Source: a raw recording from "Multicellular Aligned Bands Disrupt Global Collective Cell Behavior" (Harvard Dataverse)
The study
The authors confine cells to small printed islands and study their collective behaviour over days in culture. The cells are primary pig aortic valve interstitial cells (type inferred from the paper; files are unlabelled) on a circular collagen island, nominally 400 µm across, on a polyacrylamide gel of about 20 kPa, in standard medium (DMEM, 10% FBS).

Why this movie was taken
It is one of many untreated islands imaged about daily; separate experiments used time-lapse or calcium depletion. Single panel, 10x phase contrast, grey, no fluorescence shown; about 1 µm per pixel (inferred). Four frames: culture day 1 (0.0 h, about 24 h after seeding), day 2 (27.5 h), day 3 (50.8 h), day 4 (80.1 h). Per the paper, medium was changed every 48 h and a caspase dye (not shown) was added before imaging. Single cells cannot be followed between frames. The island was relocated and cropped each day, so focus, contrast and position vary; black margin is outside the camera field. Background was evened out, then one fixed contrast applied.

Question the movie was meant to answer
How do the number, shape and arrangement of cells on a confined island compare from day to day?

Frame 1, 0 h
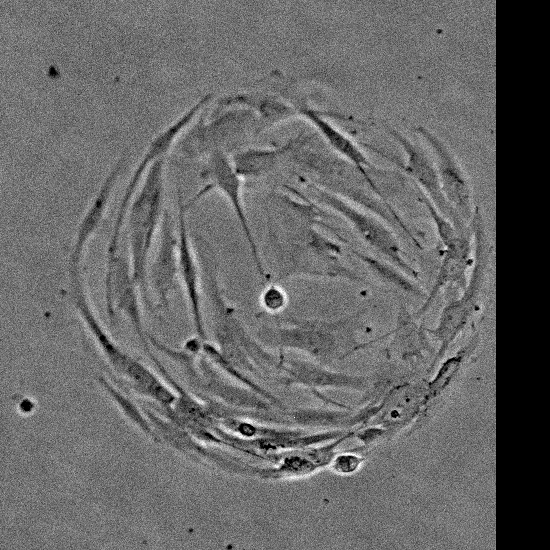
Valve interstitial cells are the fibroblast-like cells that maintain and remodel the collagen-rich matrix of the aortic valve leaflet. Here, cells presumed to be of this type grip a collagen disc through integrins and pull on the gel with actomyosin. Bare polyacrylamide gives them almost nothing to hold, so the disc's rim acts as a wall. In other work, such cells on stiff substrates tend to become contractile myofibroblasts, and confined spindle-shaped cells often align along a boundary. The daily images ask how cell number, shape and order change as cells divide, die, pull and crowd within a fixed area.

About a day after seeding, the cells have attached, spread and already outlined the island. Long spindles bend along the rim and overlap most densely along its lower arc, probably because cells at the edge can extend only along it. Inside, order is more local: a few cells lie parallel in a slanted group, one sends a long thin process toward the centre, and thinly covered areas remain between them. The island is therefore populated but probably not yet packed. A rounded, bright-edged cell near the centre and another at the lower rim could be dividing, dying or loosely attached; one phase image cannot distinguish these.

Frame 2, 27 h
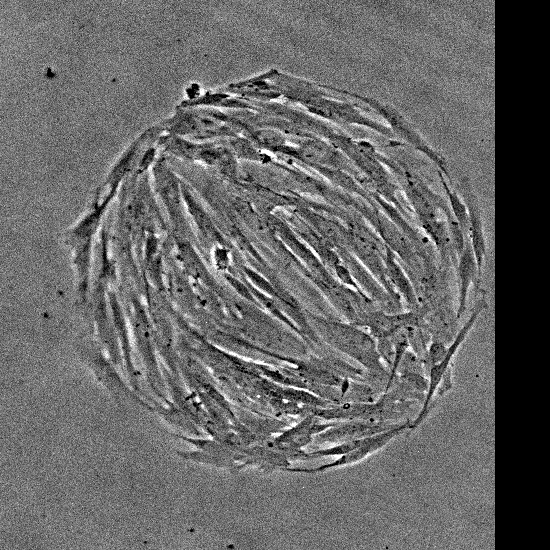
The valve interstitial cells have filled the island and turned local order into a shared axis. Slender spindles now lie side by side across the interior that was thinly covered on day 1, so cell number has almost certainly risen, most likely by division, though late attachment could add some and stronger contrast may exaggerate the crowding. Crowded spindles tend to align because lying parallel lets them pack and slide past one another.

Central cells run within about 15° of the small slanted day-1 group, which may have biased the direction. That group did not speak for the whole interior, though: spindles on the left side pointed about 50° away from it on day 1, and cells there now lean closer to the common axis. Cells on either flank bow with the rim. The two flanks converge at the upper-left end of the axis; at the opposite end cells meet at mixed angles with almost no common direction. This resembles the two mismatch points seen when other spindle cells fill a small disc and align along its boundary (PMC8767198). One cell at the lower right spans a straight chord, suggesting tension between end anchors. A dark, bright-edged body in the interior and a clump on the rim may be dying cells.

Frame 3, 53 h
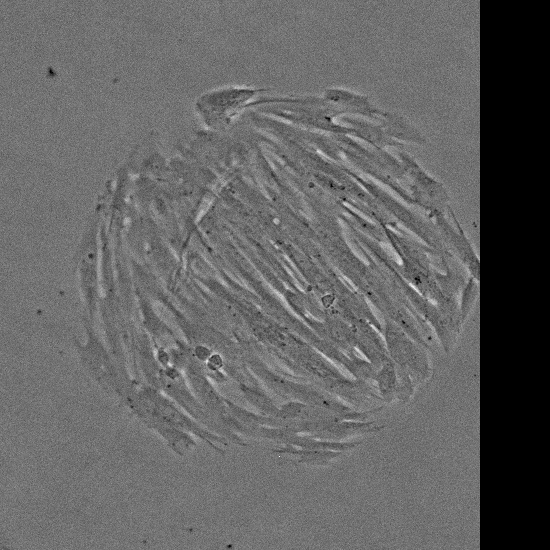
The cell layer has kept its diagonal axis and extended it, so alignment on day 3 looks like a stable collective state. Long, nearly parallel spindles now run into the lower-right end, where cells met at mixed angles on day 2, while the flanks still follow the rim. Neighbours probably steer one another by contact as they slide and turn. Order is incomplete: near the upper left, one thin cell crosses the axis, perhaps lying over the layer.

The margin has drawn in modestly at both ends of the axis. The lower-right chord cell is gone, leaving a blunt, lobed edge, and a broad cell stands out beside a notch at the upper left. Contraction along the shared axis could pull hardest there, but detachment or migration would also fit.

Several rounded bodies, some paired, could be dividing or dying cells. Weaker contrast prevents judging whether cell number changed.

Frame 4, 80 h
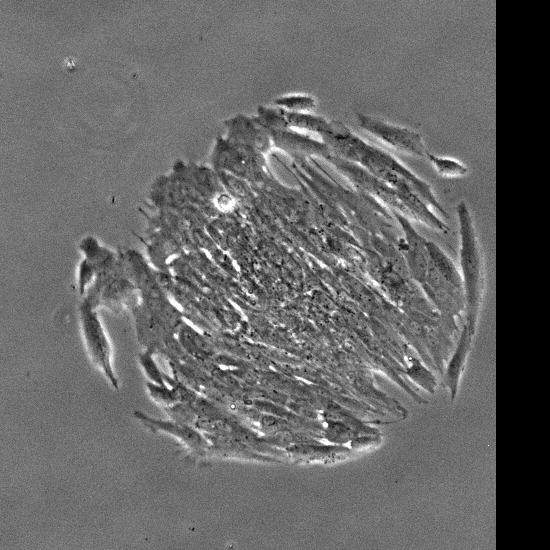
The cell layer has withdrawn further from one end of its axis and its core has changed character, while cells keep the same diagonal axis for a third day. At the upper-left end the margin lies roughly 20–30 µm further in than at 53 h, and it is scalloped and carries short spikes, probably retraction fibres still stuck to the collagen. The opposite end, already drawn in by 53 h, has hardly moved but is now split by clefts into blunt tongues. Withdrawal mainly at the axis ends fits contraction along the aligned cells; other fibroblasts on soft islands also condense inward, which depends on contractility and cell-cell adhesion (PMC8478414). Local peeling or cell loss could add to it, and nothing here shows why one end gave way more.

Several spindles at the left, right and upper right remain curved along the old rim, separated from the main layer by gaps. Their hold suggests the collagen there is still adhesive, so the layer has probably outpulled its contacts with these edge cells. Oval openings, two crossed by thin strands, could be pulled open by tension or be spaces that cells left or never covered.

In the centre, long spindle outlines give way to a short, granular texture, while the flanks keep smooth spindles. Sharper contrast alone would not favour the centre, so the core cells have probably piled up, shortened or begun to die; the image cannot say which, and cell number remains uncertain. One bright, round cell near the retreating edge could be dividing or detaching.

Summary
Valve interstitial cells, presumed from the paper, hold a collagen disc through adhesions and probably pull on it and on each other. Crowding turns neighbours parallel, the rim bends the outer cells, and tension probably builds along the shared direction.

At 0 h, about a day after seeding, spindles already lined the rim, while the interior was thinly covered and only locally ordered. By 27 h the cells had filled the island, probably mainly by division, and lay along one diagonal axis with flanks bowed along the rim. At 53 h that axis persisted and reached further into the lower-right end, while the margin had drawn in at both axis ends, by about 20–30 µm at the lower right. By 80 h the upper-left end had retreated roughly another 20–30 µm, leaving spikes, gaps and separate cells along the old rim; the lower-right end hardly moved further but split into tongues. The core turned granular as its long spindle outlines broke up. Contraction outpulling adhesion is the likeliest cause of the retreat, but force was not measured, and cell loss or local peeling could contribute.

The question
The movie answers partly. Arrangement is clearest: cells went from a rim-following ring with local order (0 h) to a shared diagonal axis (27 h), which persisted at 53 h and 80 h while the layer withdrew from parts of its boundary. Number almost certainly rose between 0 and 27 h, when the open interior filled; afterwards, overlap and changing contrast prevent a count. Shape is answered roughly: a mix of spindles and broad, thin cells gave way to mostly slender, parallel spindles by 27 h and 53 h; at 80 h spindles remain on the flanks, but outlines in the granular centre are unreadable. Three other untreated islands imaged on the same schedule broadly show the same sequence, including inward bays or clefts near axis ends and a granular core by 80 h, so this island is not unusual. Daily gaps still hide when each change occurred.

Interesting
First, the lasting axis lies within about 15° of a few parallel cells at 0 h, so early neighbours may seed the island's direction. Confidence is low: other interior cells pointed elsewhere at 0 h, and in one sister island, defocused at the start, the later axis lay about 50° from the early central direction. Three of the four islands share a similar diagonal, so a bias from the print or gel is also possible. Track nuclei by time-lapse across many islands and test whether early local angle predicts the final axis.

Second, the layer retreated at its axis ends, first at one and then more strongly at the other, while cells along the flanking rim stayed put. Aligned contraction may concentrate load at the ends, with adhesion differing between them. The pattern is clear here and recurs in the sister islands; the cause is moderately uncertain. Combine traction force microscopy with collagen and paxillin staining, and inhibit myosin.

Third, the core turned granular and oval openings, two crossed by thin strands, lay within the layer at 80 h. The core could be piling up, rounding or dying. The openings could be tension-opened tears bridged by cell processes, or spaces left uncovered or by lost cells; a similar strand-crossed opening in a sparsely filled sister island at 0 h shows that a packed, retreating layer is not required. Confidence is low. Time-lapse with membrane, cadherin, nuclear and caspase labels would separate these, and laser-cutting a strand would show whether it carries tension.

